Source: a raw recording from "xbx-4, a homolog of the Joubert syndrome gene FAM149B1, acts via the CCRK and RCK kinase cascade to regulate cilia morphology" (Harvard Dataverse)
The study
The authors examine XBX-4, the worm homolog of the Joubert syndrome protein FAM149B1, in sensory cilia. The deposit holds GFP time-lapses of amphid, phasmid and AWA cilia in wild type and dyf-18 mutants, with kymographs and particle velocities. DYF-18 is the worm CCRK kinase.

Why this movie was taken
It is one of several recordings of amphid cilia in the head of a live dyf-18 mutant, collected for possible kymograph analysis. All recordings were deposited, whether or not the authors used them. Grey is XBX-4::GFP, expressed from the xbx-4 promoter (promoter and tag order inferred from the file name). Dendrites and tissue autofluorescence may also appear. One channel, one focal plane, 512 x 512 px, 0.133 µm per pixel; 313 frames 0.301 s apart, 0 to 93.8 s. No stimulus is recorded; age, immobilisation and body orientation are unknown. Light smoothing, fixed contrast with gamma 0.5, no bleach correction; the brightest spots may clip, and brightness cannot be compared between movies. The stack was probably motion-aligned, so shifting black edges and whole-image jumps or rotations can be artefacts.

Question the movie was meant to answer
Where is XBX-4::GFP in amphid cilia without DYF-18, and does any of it move along them, and if so how fast?

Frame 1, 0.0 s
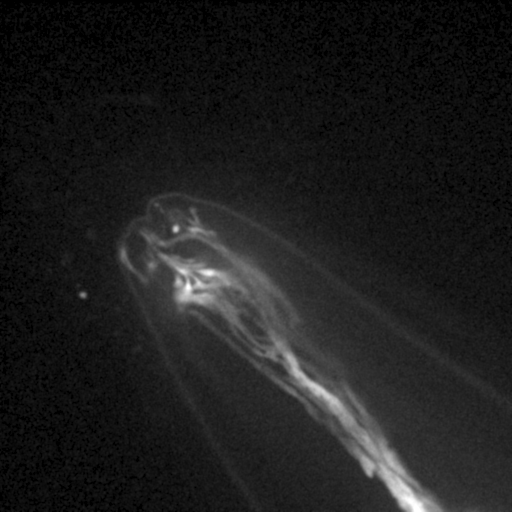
The amphid sensory neurons extend their dendrites forward in a bundle to the worm's nose, where each dendrite ends at a ciliary base and, beyond it, a cilium. In wild type, many amphid cilia run through a channel formed by glia and open to the outside. Intraflagellar transport (IFT) builds and maintains them: kinesin-2 motors carry trains outward and dynein returns them, in other studies at roughly 0.5 to 1.3 µm/s. DYF-18/CCRK is known, with the kinase DYF-5, to help control cilium length, microtubule stability and motor behaviour. The recording asks where XBX-4 goes without DYF-18, and whether it still moves along the cilia.

In this mutant the neurons make plenty of XBX-4::GFP, and much of it fills the dendrites, which form a bright bundle that separates into finer strands near the nose. About 10 µm behind the tip, strongly labelled endings crowd together and narrow forward, probably the ciliary bases and proximal cilia of one amphid. Fainter processes continue toward the nose, so some protein may enter cilia, but no second marker defines where the cilia begin. A smaller branched group nearby may be the other amphid or other sensory endings. One frame cannot show transport.

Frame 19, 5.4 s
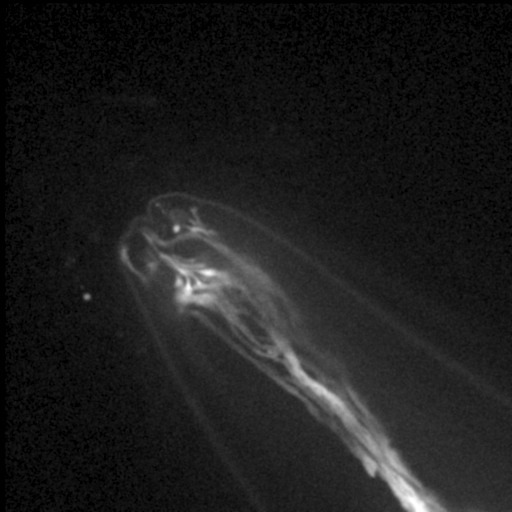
XBX-4::GFP holds a steady distribution over these 5 s: the dendrites stay filled, the crowded endings behind the nose keep their shape and brightness, and the fainter processes ahead of them neither lengthen nor brighten visibly. No discrete particle can be followed along any process. A compact spot near the nose also stays put within the head, so it behaves like a fixed accumulation or autofluorescent body, not like cargo in transit.

This does not rule out transport. At typical IFT speeds, a train would cover roughly 3 to 7 µm in this time, about a cilium's length, and protein entering and leaving at equal rates would look unchanged. A bright background pool could also hide faint trains. The even dendritic filling probably reflects freely diffusing or loosely bound XBX-4, but steady brightness alone cannot separate that from an anchored pool. The head's slight drift, mostly removed by alignment, accounts for the small displacements.

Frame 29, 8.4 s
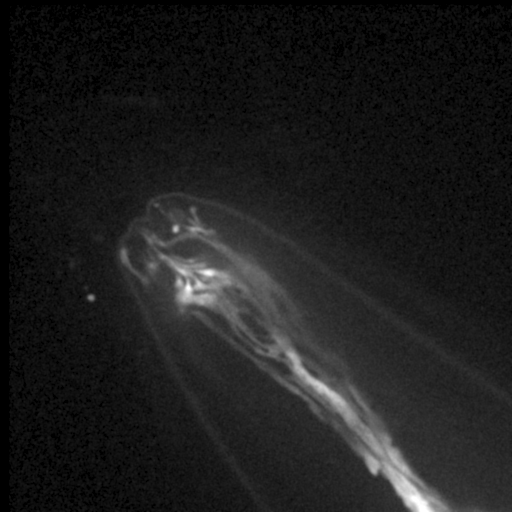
XBX-4::GFP stays where it was for another 3 s, so no net redistribution is visible in the DYF-18-deficient neurons. The dendrites keep the same brighter and dimmer stretches along their length. These fixed stretches probably reflect local thickness and overlapping strands rather than packets of cargo, since cargo carried by dendritic motors should shift along the strand. The crowded endings behind the nose and the fainter processes ahead of them also keep their pattern, and no spot can be followed moving out or back.

An IFT train at usual speeds would travel about 1.5 to 4 µm in this time, so a bright, isolated one on a thin process might have shown. Dim trains, especially over the bright endings, could still be missed, and only kymographs along single cilia would settle it. Farther back, the whole dendrite bundle swings sideways by about 0.3 µm, across its length and not along it, while a particle outside the worm slips about 0.5 µm rearward relative to the aligned head. The worm is therefore probably creeping forward and bending slightly, which is head movement and not XBX-4 transport.

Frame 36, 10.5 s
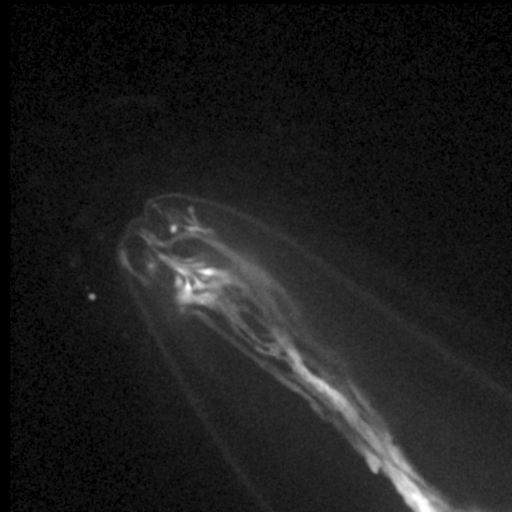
XBX-4::GFP keeps the same distribution in the DYF-18-deficient neurons for another 2 s. The dendrites stay filled, and the crowded endings and fainter forward processes keep their pattern, so no net loading or emptying is visible. No spot can be followed along a process in either direction. The nose and the compact spot inside it shift forward together by a few tenths of a micrometre, while the crowded endings barely move. This fits slight flexing of the head tissue, though imperfect alignment could contribute, and the spot still does not behave like cargo.

An IFT train at usual speeds would advance only about 0.15 to 0.4 µm between successive recorded frames, so sampling is fast enough to follow one. The harder limit is probably contrast: a few XBX-4 molecules on a train could be lost against a large soluble or anchored pool and overlapping cilia. Absence of visible trains is therefore not yet evidence that DYF-18 loss stops XBX-4 transport.

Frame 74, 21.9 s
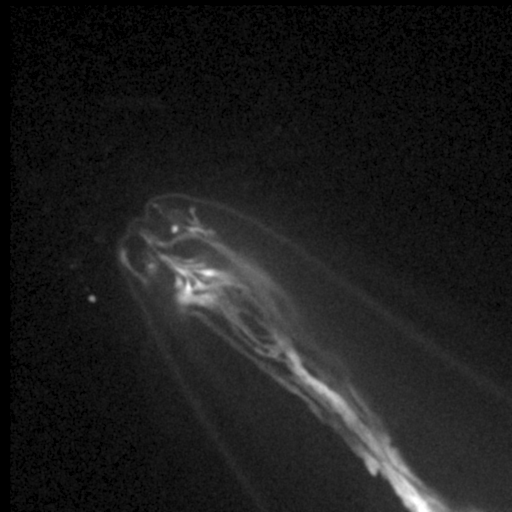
The DYF-18-deficient neurons keep XBX-4::GFP in the same places for another 11 s, with no visible net movement between dendrites, crowded endings and the fainter processes ahead. At usual IFT speeds a train could cover about 6 to 14 µm in this time, enough to traverse a typical amphid cilium, yet no spot can be followed along any process. The views compared here are about 2 s apart, so a faint train could still pass unnoticed.

A freely diffusing protein of this kind would probably spread over several micrometres in 11 s. The endings' lasting brightness therefore suggests either retention of XBX-4 near the ciliary bases or simply more cytoplasm and overlapping membranes there; photobleaching recovery would separate these. The compact spot in the nose drifts slightly rearward with the neighbouring branched endings, further evidence that it moves with the tissue rather than as cargo.

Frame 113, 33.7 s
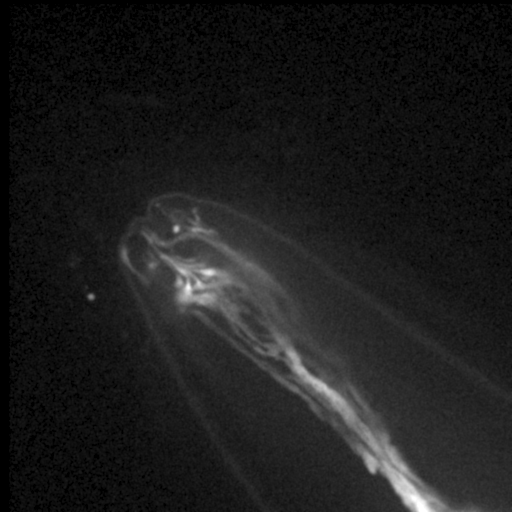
The DYF-18-deficient neurons keep XBX-4::GFP in the same compartments over another 12 s. The filled dendrites, crowded endings and faint forward processes keep their pattern, and no spot can be followed along any of them. A small bulge on the side of the dendrite bundle also holds its place, although motor-driven cargo at about 1 µm/s would have travelled over 10 µm. It is therefore probably a varicosity or a bend in one dendrite, filled like its neighbours.

The crowded endings do dim, by about 9%, with most of the loss between 29 and 34 s, and they stay dimmer. Protein leaving the endings is one explanation, but the loss coincides with a rearward shift of the nose spot, the branched endings and the lip outline by about 0.2–0.3 µm, while the dendrites behind keep their brightness. A small tilt that moves the endings partly out of focus fits better than XBX-4 leaving them; photobleaching alone would not be so abrupt or so local. A large pool, whether anchored or exchanging in balance, remains the simplest reading, and faint IFT-linked movement remains untested.

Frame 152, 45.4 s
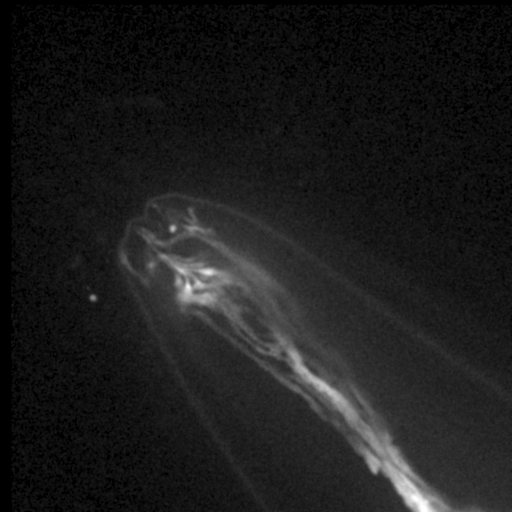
The DYF-18-deficient neurons still show no net redistribution of XBX-4::GFP. The crowded endings, the forward processes and the strands feeding them keep their pattern over these 12 s, and no spot can be followed along any of them. The dendrites' brighter stretches and the side bulge also hold position.

What moves is the nose tissue. The compact spot and the neighbouring branched endings creep forward together by roughly 0.5 µm while the crowded endings stay nearly fixed, reversing their earlier rearward drift. That is about 0.04 µm/s, more than tenfold slower than typical IFT, and it is shared by separate structures, so the head tip is probably flexing or stretching slightly under muscle tone. Such flexing could tilt a kymograph line, making even a stationary accumulation look slowly mobile, so only faster movement along a single cilium would be good evidence of transport. Views about 2 s apart still leave faint trains untested.

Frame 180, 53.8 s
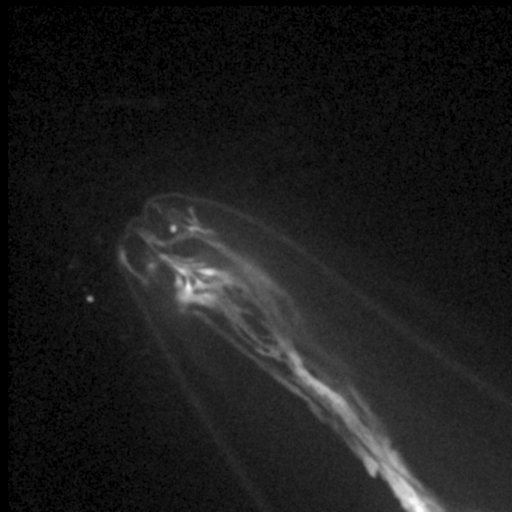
The DYF-18-deficient neurons hold XBX-4::GFP in the same compartments for another 8 s. The crowded endings and the thin processes ahead of them keep their pattern, and no spot can be followed along them, so the large pool still looks retained or in balanced exchange. Views about 1.3 s apart would let an IFT train advance roughly 0.7 to 1.7 µm between them, but dim trains could still be missed.

The nose spot and branched endings have stopped creeping forward. Farther back, the dendrite bundle and its side bulge shift together by a few tenths of a micrometre, mostly sideways, while the crowded endings barely move. The worm is probably bending its head slightly, although imperfect alignment could contribute. A dendrite strand beside the bundle and a looping one behind the endings also look sharper, more likely because they tilted into focus than because they gained XBX-4.

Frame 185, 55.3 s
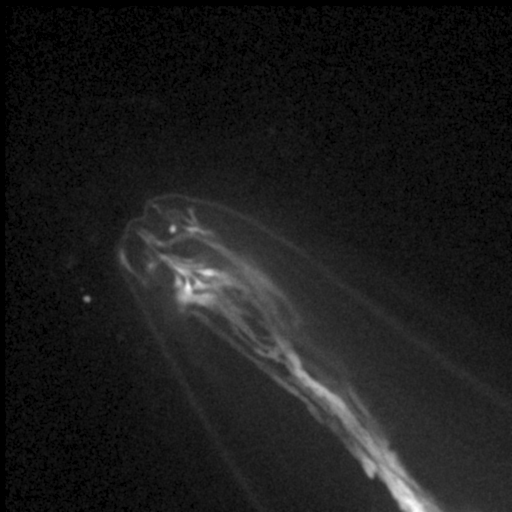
The DYF-18-deficient neurons keep XBX-4::GFP where it was over these 1.5 s. The crowded endings, the forward processes and the strands feeding them hold their pattern, and no spot advances consistently along a process even from one recorded time point to the next, 0.3 s apart. A train at usual IFT speeds would have moved about 0.75 to 2 µm, so this is a better test for bright, isolated trains than the sparser views. Faint ones on the overlapping endings could still be missed, and trains may simply be infrequent.

The dendrite bundle, its side bulge and both body-wall outlines shift together by a few tenths of a micrometre, mostly sideways, while the nose and endings stay nearly fixed. Because the outer wall moves with the dendrites, this is whole-head bending or residual alignment rotation, not dendritic cargo. Alignment also hides some real head movement: a particle outside the worm shifts about 0.4 µm relative to the head.

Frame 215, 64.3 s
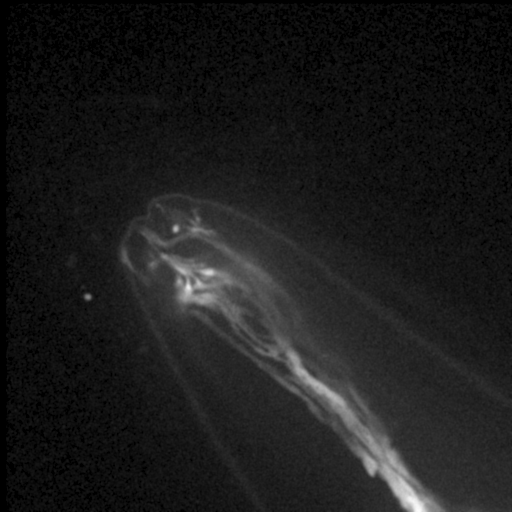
The DYF-18-deficient neurons keep XBX-4::GFP in the same compartments for another 9 s. The individual bright endings behind the nose remain recognisable, the dendrites stay filled, and no spot can be followed along the forward processes. The endings do lose about 9% of their signal, half of it within about 2 s near 63 s, which brings them to roughly 77% of their starting brightness. Slow emptying could contribute, but the dendrites behind do not dim over those 2 s, and the drop comes as the nose shifts, so tilt out of focus on top of gradual photobleaching is more likely. Whether losing DYF-18 causes the accumulation cannot be judged without a matching wild-type recording.

The nose tissue draws rearward again: the compact spot, the branched endings and the outline of the lips all shift by about 0.3 µm, mostly after 62 s, while the crowded endings stay nearly fixed. The tip is probably flexing rather than carrying cargo. The branched endings also change their apparent forking and a looping strand behind the crowded endings blurs, probably because small tilts bring different parts into focus rather than because the endings remodel.

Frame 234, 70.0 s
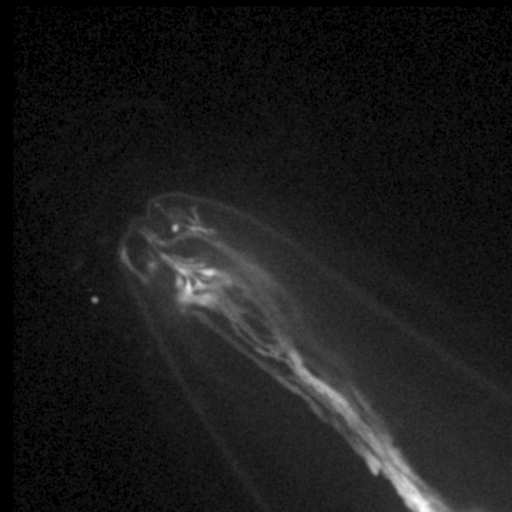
XBX-4::GFP keeps its distribution in the DYF-18-deficient neurons for another 6 s. The individual endings behind the nose remain recognisable, the dendrites stay filled, and no spot can be followed along the forward processes. At usual IFT speeds a train would advance about 0.5 to 1.2 µm between these views, roughly 1 s apart, so a bright, isolated one should have been traceable. Faint or rare trains remain possible.

The worm itself is slowly moving. A particle outside it slips about 1.1 µm rearward relative to the aligned head, so the head probably creeps forward at about 0.2 µm/s, assuming the particle is fixed. The nose spot and branched endings barely shift, while the rear dendrites, their bulge and both body walls swing sideways together by about 0.5 µm, as expected if the head turns slightly about its tip or alignment leaves some rotation. One lip outline becomes more complete, more likely through a small tilt or focus shift than through XBX-4 arriving there.

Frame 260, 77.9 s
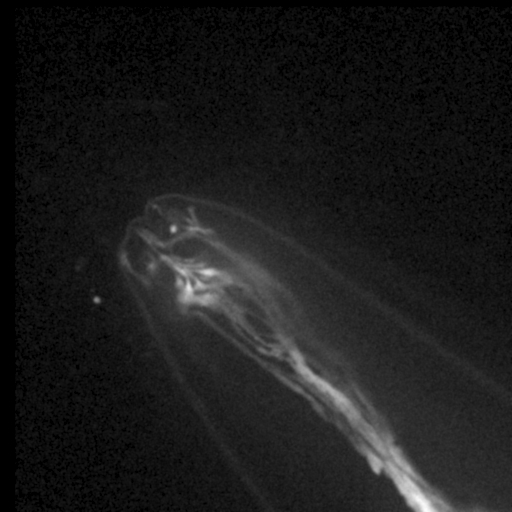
The DYF-18-deficient neurons keep XBX-4::GFP in the same compartments for another 8 s, so the pool still looks retained or in balanced exchange. The individual endings behind the nose, the strands feeding them and the side bulge on the dendrite bundle all persist. No spot can be followed along the forward processes, although views more than 1 s apart could miss faint or brief trains.

The head's forward creep has nearly stopped: the outside particle slips only about 0.2 µm relative to the head, or 0.03 µm/s. The frame's alignment edge shifts by a similar amount, which supports the earlier assumption that the particle is fixed and the worm moves. The nose spot and branched endings edge forward together by about 0.2–0.4 µm while the crowded endings hold still, again fitting a flexing tip. The lip outline that had become more complete now fades as a nearby process sharpens, more likely a small tilt or focus change than XBX-4 moving between them.

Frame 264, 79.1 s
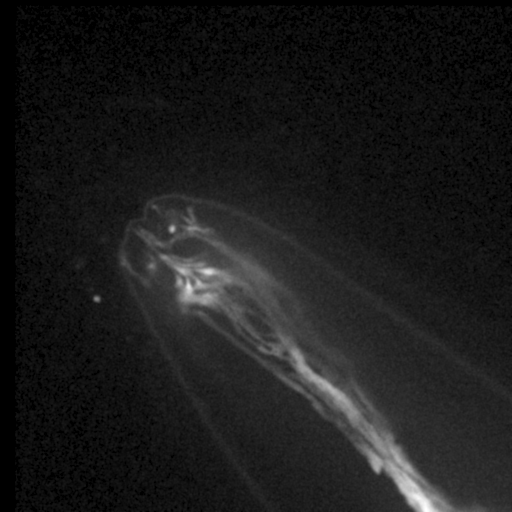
The DYF-18-deficient neurons keep XBX-4::GFP in place through another 1.2 s. A train at usual IFT speeds would have covered about 0.6 to 1.6 µm, yet no spot advances steadily along the forward processes. The looping strands behind the endings and the side bulge on the dendrite bundle also stay put, so no bright dendritic cargo is evident either.

Followed at every recorded time point from the start to 79 s, six processes around and ahead of the endings show no moving track above the noise. On the three checked for sensitivity, a single train moving at about 0.8 µm/s would have stood out if it had added roughly 10% to the local signal. This argues against bright XBX-4 trains on the processes in focus, even occasional ones. Trains carrying less than that, or hidden where cilia overlap, remain possible, as expected if only a small part of a large pool rides on IFT.

The nose spot edges forward by about 0.2 µm, with a similar or smaller shift of the branched endings, while the crowded endings hold still. The tip is probably still flexing slightly, although a shift this small is close to alignment error.

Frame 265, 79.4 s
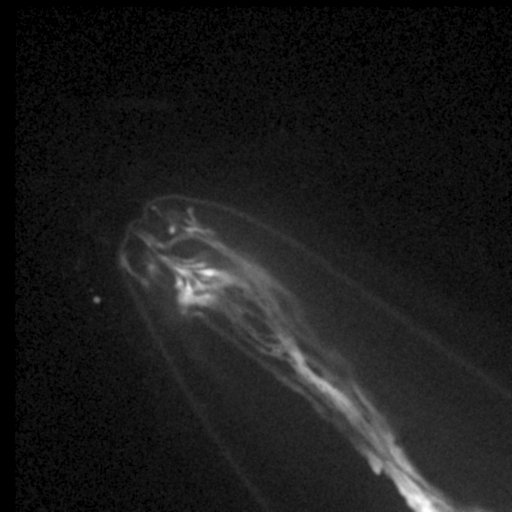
The neurons of this DYF-18-deficient worm come to be sectioned at a different depth within 0.3 s, while XBX-4::GFP itself appears not to redistribute. The strands leading back from the branched endings and a strand beside the main bundle sharpen, as those on the opposite side blur and the nose spot dims by about a third. The crowded endings and the side bulge stay in place, but the endings brighten by about 14%, so much of their earlier gradual dimming was probably loss of focus rather than loss of protein.

These changes appear together over more than 20 µm, whereas a train at usual IFT speeds would move only 0.15 to 0.4 µm, and diffusion could not carry protein that far so quickly. The opposite changes on the two sides also argue against simple bleaching. The particle outside the worm dims by more than a quarter at the same moment, so the focal plane or the whole preparation probably moved; a muscle twitch inside the head would not explain that by itself. In a kymograph, this would give an abrupt brightness step rather than a sloping track.

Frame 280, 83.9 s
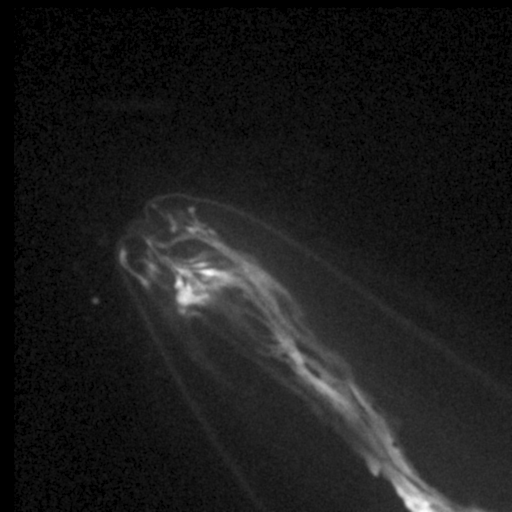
The neurons of this DYF-18-deficient worm show no clear redistribution of XBX-4::GFP, but the optical section through them steps again. After the change at 79.4 s the new section holds steady for about 4 s; then, at 83.9 s, a second shift in the same direction further sharpens the dendrites leading back from the branched endings and blurs the strands on the opposite side of the bundle. The crowded endings brighten by another 5% and the stationary particle outside the worm falls to about half its previous brightness, so microscope focus or whole-sample movement is more likely than a muscle twitch alone.

The nose spot gives way to a short, thin process in the same place. It may therefore be part of a sensory ending cut by the focal plane, which weakens the earlier autofluorescence explanation. The foremost 1–2 µm of the process ahead of the crowded endings fades as endings near the lips brighten. Loss of focus probably explains this better than shortening or transport, since no spot travels between them. The crowded endings and side bulge persist.

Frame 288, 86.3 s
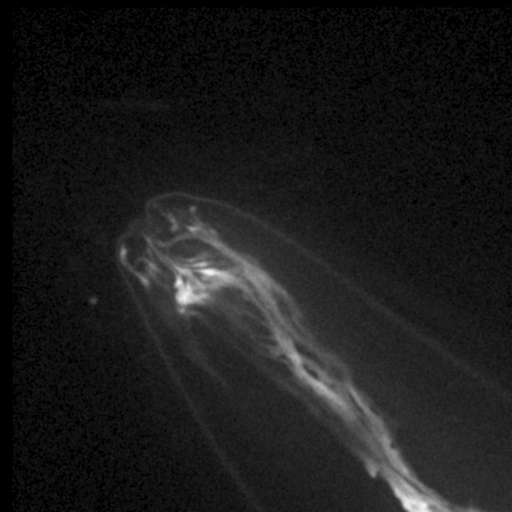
The neurons of this DYF-18-deficient worm keep XBX-4::GFP in the same compartments for another 2.4 s. The crowded endings hold their pattern and brightness, and the gap between two strands of the dendrite bundle stays open in the same place, so neither bulk transport nor dendrite remodelling is evident. A train at usual IFT speeds would move about 1.2 to 3 µm, yet no spot can be followed along the forward processes, though faint ones could be missed.

The rear dendrites and side bulge swing sideways together by roughly 0.3 µm while the crowded endings stay nearly fixed, again fitting slight head turning or residual rotation. The outside particle shifts about 0.2–0.3 µm away from the nose, so the head has probably drawn back slightly. The processes at the nose fade a little further as part of a curved ending near the lips becomes clearer. The brightness of the rest of the head hardly changes, so a small local tilt, with no signal passing between the two, explains this better than XBX-4 exchange.

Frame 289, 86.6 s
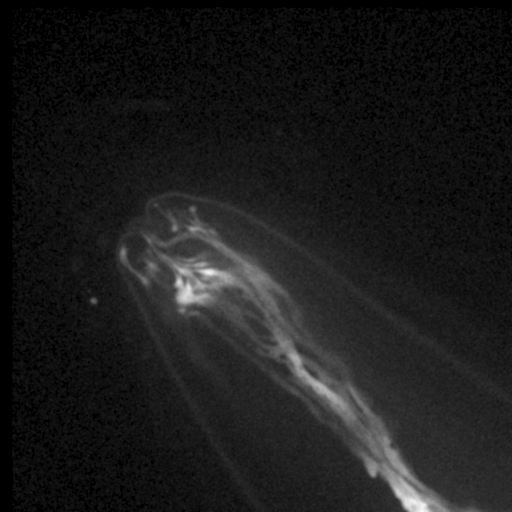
The neurons of this DYF-18-deficient worm have shifted in depth relative to the focal plane again, this time undoing roughly the second shift, the one at 83.9 s. XBX-4::GFP itself shows no sign of redistributing. Within 0.3 s, the looping dendrites behind the crowded endings and a separate strand beside them begin to reappear along more than 10 µm, while strands on the opposite side of the bundle blur and the gap between two of them becomes less distinct. A train would move only 0.15 to 0.4 µm in that time. The outside particle also brightens, to nearly twice its previous level, so focus or whole-sample movement remains more likely than a twitch alone.

The short spurs on the bundle's side now continue as thin dendrites that run from near the endings and join it roughly 14 µm farther back. They were therefore probably partial optical sections of XBX-4-filled dendrites, not sprouts or cargo. The crowded endings and side bulge stay in place, and nothing can be followed moving along the forward processes.

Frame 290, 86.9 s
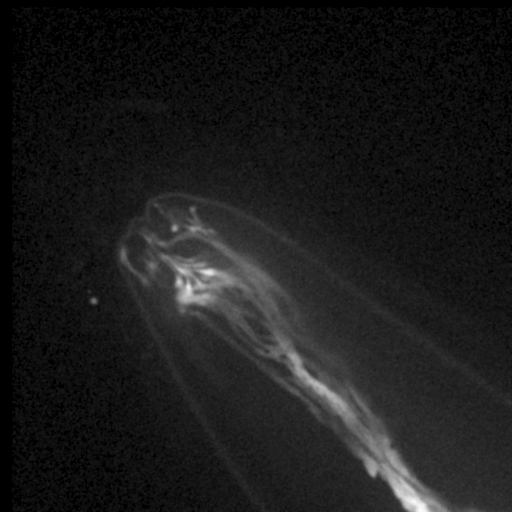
The head of this DYF-18-deficient worm is still shifting in depth relative to the focal plane, and in the same direction as 0.3 s ago. The reversal that began at 86.6 s is therefore a movement spread over at least two recorded intervals, not a single jump. XBX-4::GFP shows no sign of redistributing. The looping dendrites behind the crowded endings resolve into separate strands with clearer gaps. The dendrites leading back from the branched endings blur at the same time, too far apart and too quickly for motor transport or diffusion.

At the nose, the short process appears again as a compact spot in nearly the same place. This supports the idea that both views are sections of one XBX-4-containing sensory ending, so the spot's return need not mean that cargo arrived. The crowded endings separate slightly better but keep their arrangement, consistent with a stable pool near the probable ciliary bases. No spot can be followed along the forward processes, although one 0.3 s step during a depth change is a weak test.

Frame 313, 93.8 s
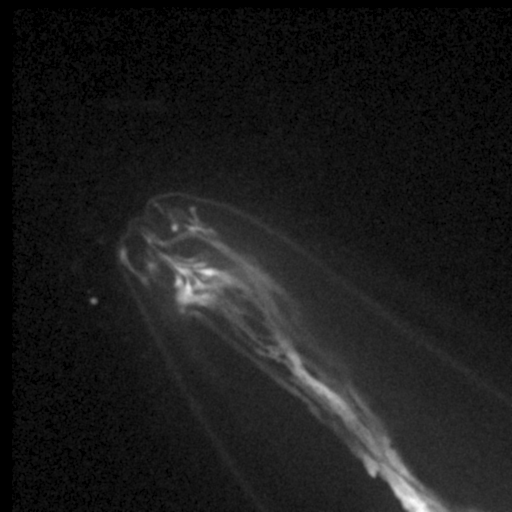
The neurons of this DYF-18-deficient worm end the recording with XBX-4::GFP in the same compartments. Nothing in the section has moved since 86.9 s: the nose spot, branched endings, crowded endings and side bulge hold their places to within a few hundredths of a micrometre for 7 s, with only slight changes in the sharpness of the strands. A thin process from the lip can be traced close to the nose spot, again fitting a sensory ending cut by the focal plane.

A train at usual IFT speeds could travel about 3.5 to 9 µm in this time, yet no spot can be followed along the forward processes. Faint ones could still be missed.

Over 94 s, the movie therefore supports a large, persistent XBX-4 pool in dendrites and probable ciliary bases, with weaker signal in possible cilia. The endings finish about 15% dimmer than they began, similar to the dendrites behind them, which photobleaching and depth changes can explain without net loss of protein. It shows no resolvable transport, so it gives no speed. Whether DYF-18 loss alters either needs wild-type recordings analysed in the same way, cilium by cilium.

